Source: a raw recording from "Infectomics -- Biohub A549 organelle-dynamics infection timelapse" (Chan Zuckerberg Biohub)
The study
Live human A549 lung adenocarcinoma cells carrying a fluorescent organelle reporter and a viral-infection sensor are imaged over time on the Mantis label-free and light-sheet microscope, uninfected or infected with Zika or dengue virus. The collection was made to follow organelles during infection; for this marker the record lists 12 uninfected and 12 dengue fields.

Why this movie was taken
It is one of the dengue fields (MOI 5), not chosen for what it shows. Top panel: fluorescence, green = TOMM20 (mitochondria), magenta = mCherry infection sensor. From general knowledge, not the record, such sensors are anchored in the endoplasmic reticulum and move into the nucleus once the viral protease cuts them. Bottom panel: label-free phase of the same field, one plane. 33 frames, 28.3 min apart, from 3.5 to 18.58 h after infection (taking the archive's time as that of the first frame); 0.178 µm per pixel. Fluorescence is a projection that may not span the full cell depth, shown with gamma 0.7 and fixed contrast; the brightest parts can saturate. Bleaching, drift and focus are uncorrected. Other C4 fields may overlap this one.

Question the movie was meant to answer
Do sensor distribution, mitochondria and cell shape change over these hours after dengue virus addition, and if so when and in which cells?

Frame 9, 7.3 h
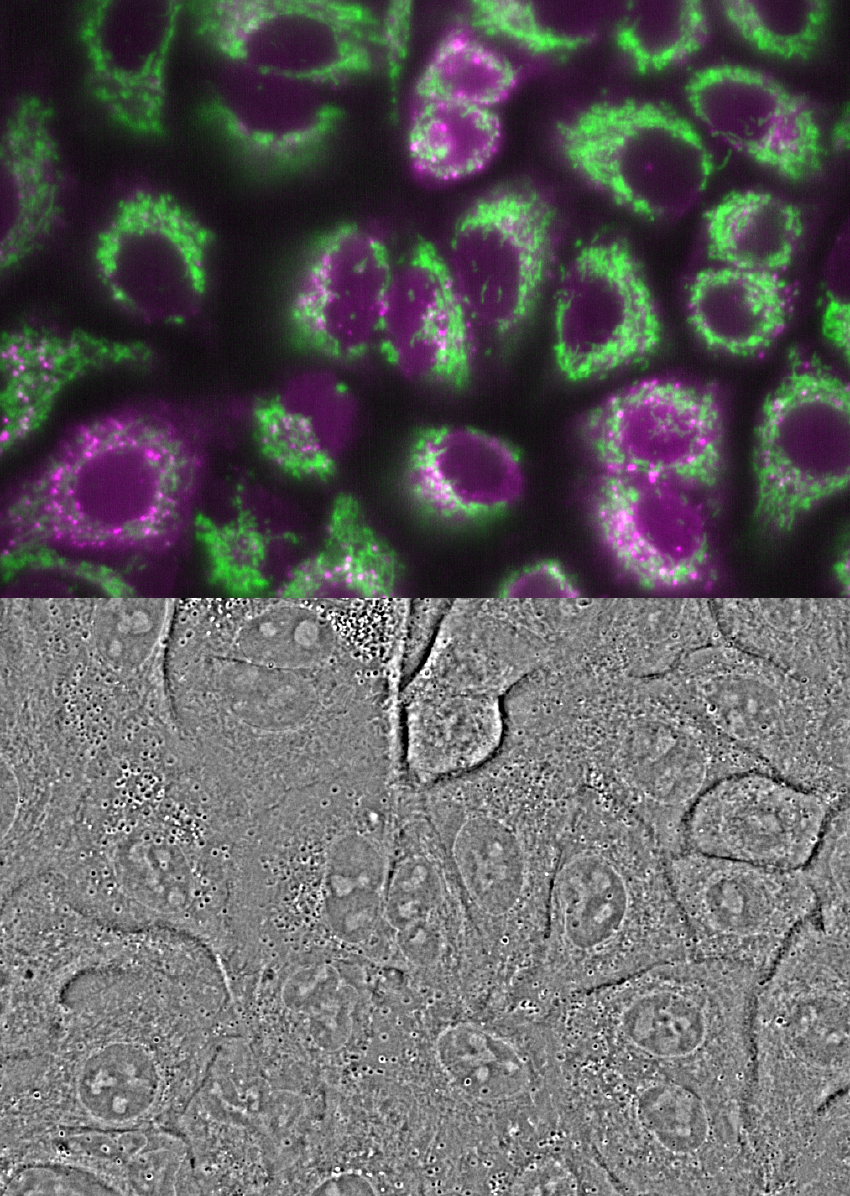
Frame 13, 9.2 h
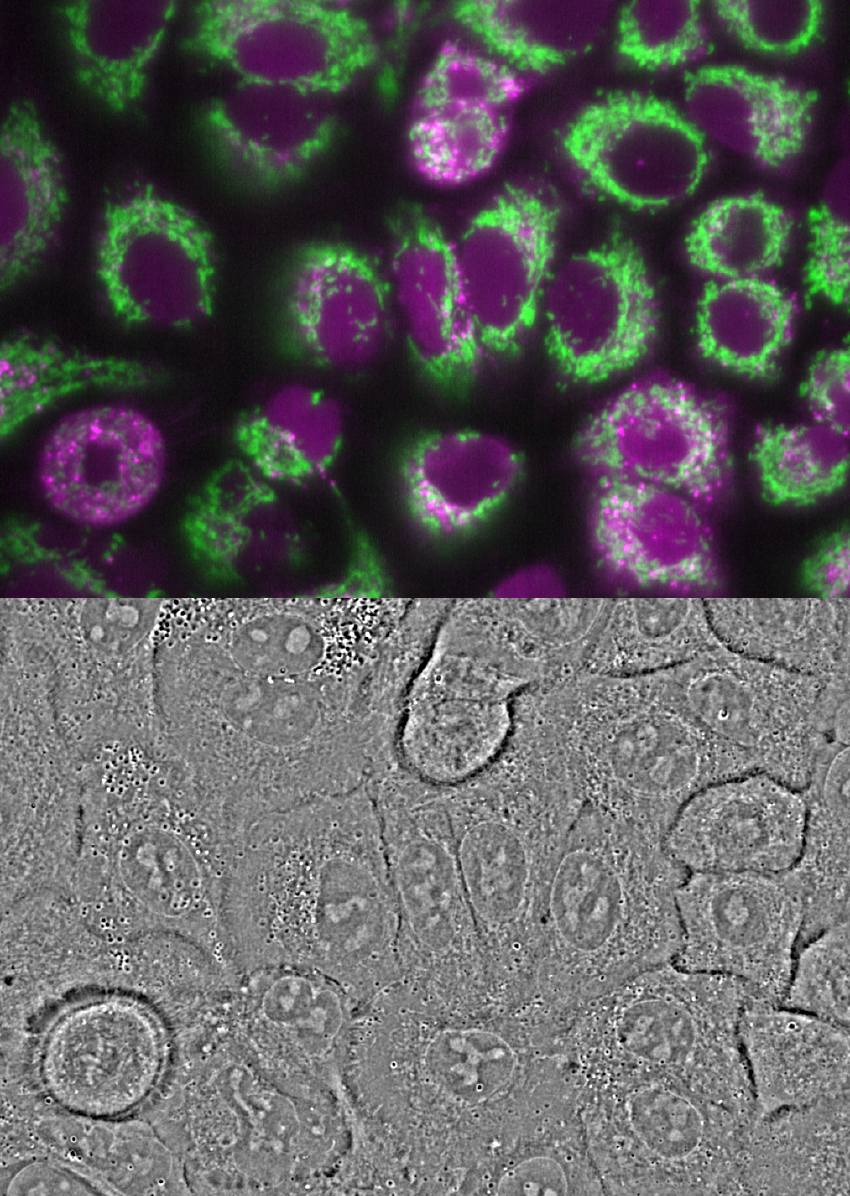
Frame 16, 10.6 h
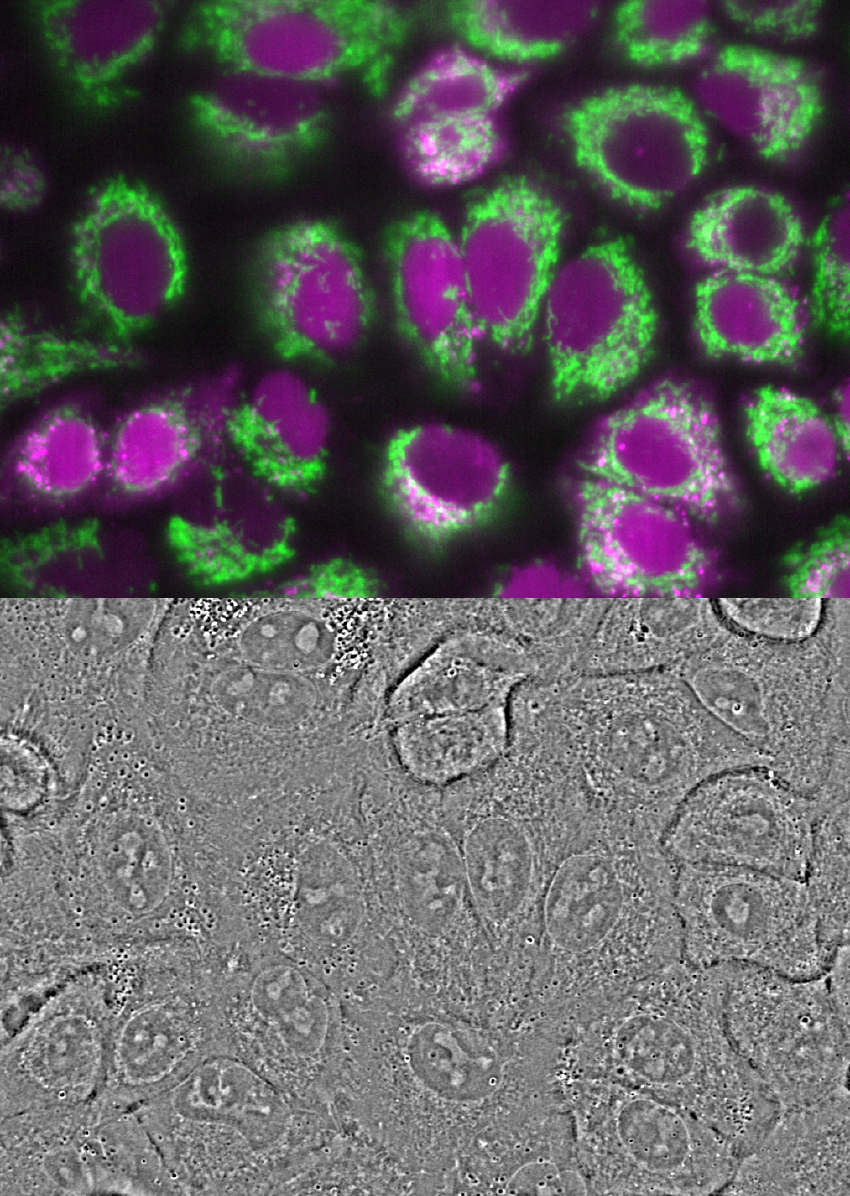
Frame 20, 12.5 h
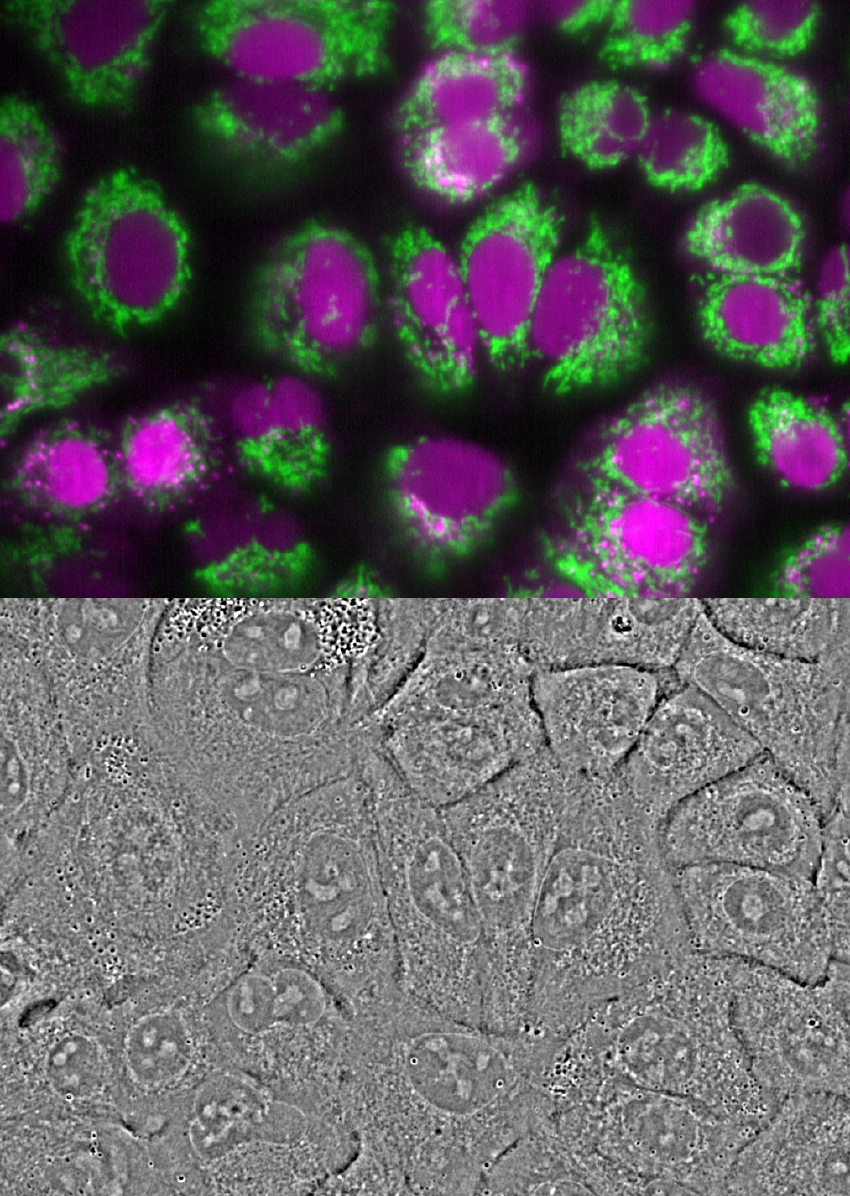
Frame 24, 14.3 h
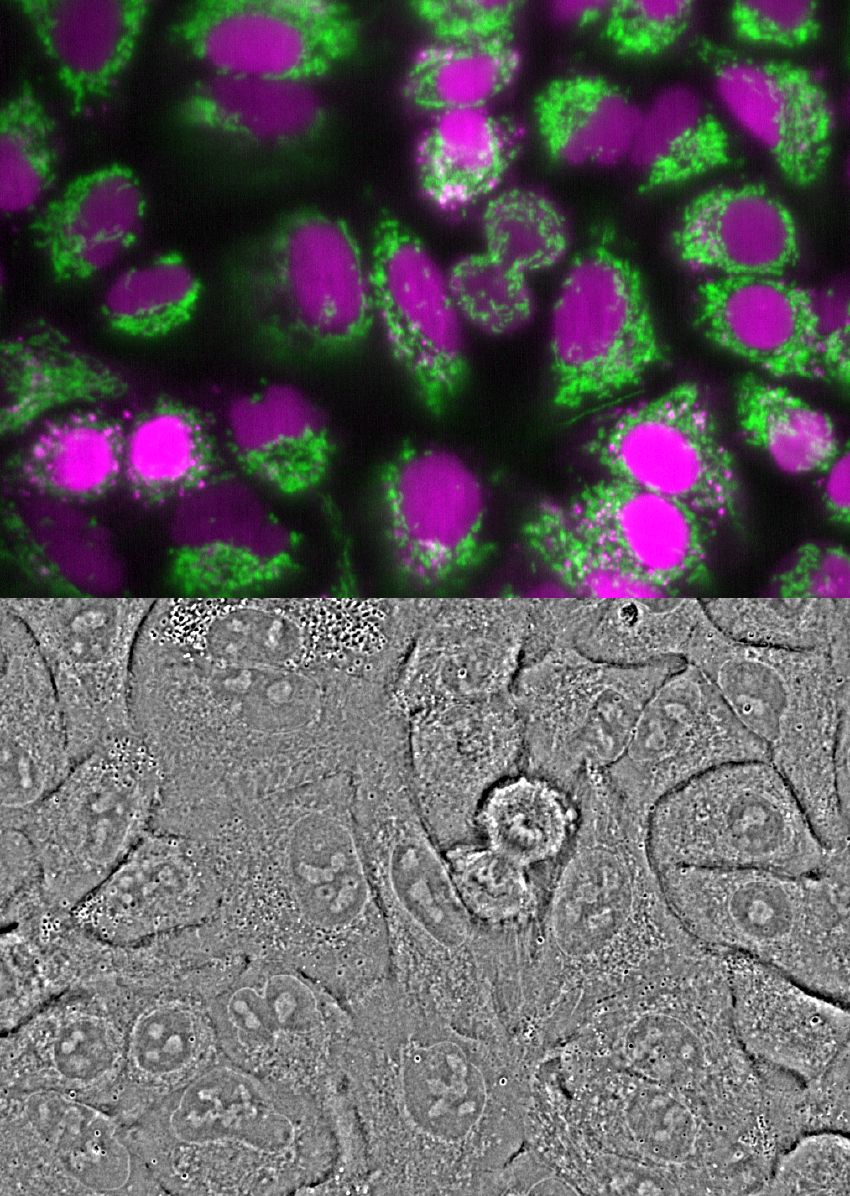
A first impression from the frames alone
Nuclear sensor jumps across one mitosis although the mother had little nuclear sensor, as if division itself speeds sensor release. Seen: at 8.7 h the mother has abundant perinuclear mCherry but a dim nucleus. She is in mitosis at 9.2 h, and by 10.1-10.6 h both daughter nuclei are bright, well above hers, and keep rising. The notes treat this as import of an existing soluble pool. If import takes about half an hour, as in the daughters at 14.3-14.8 h, a pool freed before mitosis should already have filled the mother's interphase nucleus. Inference: much of the sensor was cut during or just after mitosis. ER reorganisation could mix protease and substrate, or viral translation or protease access could change. Alternatively, a cut sensor was retained at the ER and freed by mitosis. The low-expressing upper-right daughters show no such jump, so the effect may scale with uncut sensor. Mitosis could thus both mark and distort infection timing.

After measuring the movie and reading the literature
Dim starting nucleus was already entering division
The nuclear infection signal of one dividing dengue-infected cell seems to jump mainly because the "before" picture was taken as she entered division, after her slowly filling nucleus had just dimmed; whether division also speeds the signal a little remains unsettled.

First, what could not be settled. Showing that division speeds sensor release needs full-depth integrated signal and a protease or mitosis block. Neither exists here, and two of the three proxies available went against the plain explanation.

What is seen is one family. In the mother the nuclear sensor climbs from 0.158 to 0.234 between 6.8 and 8.2 h, then drops to 0.118 at 8.7 h (hand-placed). Phase shows nucleoli and nuclear outline gone at 8.7 h, and the next frame is a rounded mitotic cell. The reader's 'dim mother' is thus a cell entering mitosis. The argument that an already freed pool should have filled her nucleus fails: it was filling, then dispersed. Envelope permeabilisation and re-import are inferred; a late mitosis in another field shows dispersal and recovery in consecutive frames.

From the last interphase frame the daughters gain 1.91 and 2.03 fold in four frames; 5 and 3 of 16 nuclei that did not divide in the window do as much. Fourteen of those 16 begin release at f9-f15, about when this mother divides. Against this, the daughters' nuclear/cytoplasmic ratio gains 3.2-4.2 fold in five frames, matched by 0 of 16, and projected nuclear signal rises 3.3-4.2 fold. Only two comparators have similar brightness. Compaction does not rescue the account, because the daughters' summed projected area grew.

Projection could produce much of the excess. The family's total falls to 3280 in mitosis and reaches 7305 later, so the slab does not hold the whole cell; rounded daughters also add haze, and an uninfected daughter shows a brief rise.

Other divisions are mixed. In the two other C4 fields, 0 of 4 measured divisions sustain a fast rise; one daughter stays flat for four frames, and one pair shows no sustained filling for hours. In the main movie the right-edge family fills quickly, which favours acceleration, although it coincides with the field-wide onset. Other3 daughters also lead a dimmer non-dividing neighbour. Two of two measured uninfected divisions lack lasting filling, with noisy values. All infected sensor cells come from one well.

The nearest opened paper, PMC9640912, reports the same kind of dengue reporter entering nuclei from about 8 h and continuing to rise. PMC12336820 finds protease preference for ER sheets, a possible but untested mechanism. What remains is a practical caution, for this sensor in this well: do not score nuclear signal at mitotic entry or just after division. A modest mitotic boost stays possible, at about 18%.

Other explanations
1. Mitosis briefly speeds cleavage or protease access. For: N/C gain 3.2-4.2x (0 of 16 comparators); integrated gain 3.3-4.2x; right-edge family N/C 0.56 (f9), 1.11 (f13), 3.26 (f16), quicker than non-dividing track 22 (about 0.9 at f13, 2.5 at f18); other3 daughters (0.21-0.25 at f9) lead a dimmer non-dividing neighbour (0.08 at f9, 0.11 at f14). Against: in other3 and other5, 0 of 4 measured divisions sustain a fast rise: other3 D1 0.246 at f9, 0.242 at f13; other5 4/9 climbs gradually (0.17 to 0.25-0.27 by f12); other5 7/10 gives 0.09 to 0.12/0.16 then 0.11/0.20 by f16; other5 12/15 no sustained rise for hours. About 18% for some boost.
2. Cut sensor retained at the ER and freed by mitosis. It predicts the same images; untestable here. About 5%, within the 18%.
3. Optics and geometry: rounded daughters, haze, or more of the cell in the slab. An uninfected daughter reads 0.180 (f24) then 0.124 (f25) against 0.10 in its mother. Could produce the early step and part of N/C and integral; not the later rise past 0.7. About 12% as the main cause of the excess over interphase.

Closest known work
Nearest opened: PMC9640912 (passages), ER-anchored FlavER reporter in U2OS with DENV: nuclear translocation from about 8 h, half-maximum about 14 h, linear rise, none in mock. Same: sensor behaviour and timing. Differs: cell and reporter; the passages returned, with mitosis and division among the search words, report no mitosis effect.
PMC12336820 (passages): DENV protease cleaves ER-sheet but not detectably tubule reporters; a possible mechanism for the rival, not tested in mitosis in the passages read.
PMC8129912 (abstract only): nuclear envelope remodelling in mitosis; context.
Left as new: only the caution that this sensor dims at mitotic entry and refills afterwards, expected from nuclear envelope breakdown.

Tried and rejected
Needed but impossible here: protease inhibitor, cleavage-resistant sensor, CDK1 inhibitor, full-depth integration, replicate wells. 
Compaction as the explanation: late-dividing main tracks 12/21 go from 0.55-0.58 to 0.65-0.81 (1.1-1.5x), but the focal daughters' summed projected area grew, and other3 track 15 keeps rising after division (0.55 at f23 to 0.80 at f30), so it is dropped as evidence for the focal family. 
Whole-family integration: total not conserved. Crosstalk: TOMM20 is dark in the nucleus at f12-f16. 
Lost or failed runs: a check saved nothing (rerun); a check missing file; a check stopped on changed labels (redone). Automatic tracks are unreliable across mitosis, so nuclei there were placed by hand. Cytoplasm rings had different radii for mother, daughters and comparators and can include puncta or neighbours, so N/C is weaker than concentration. The main upper-right daughters born at 12.0 h were viewed but not reliably measured after birth.

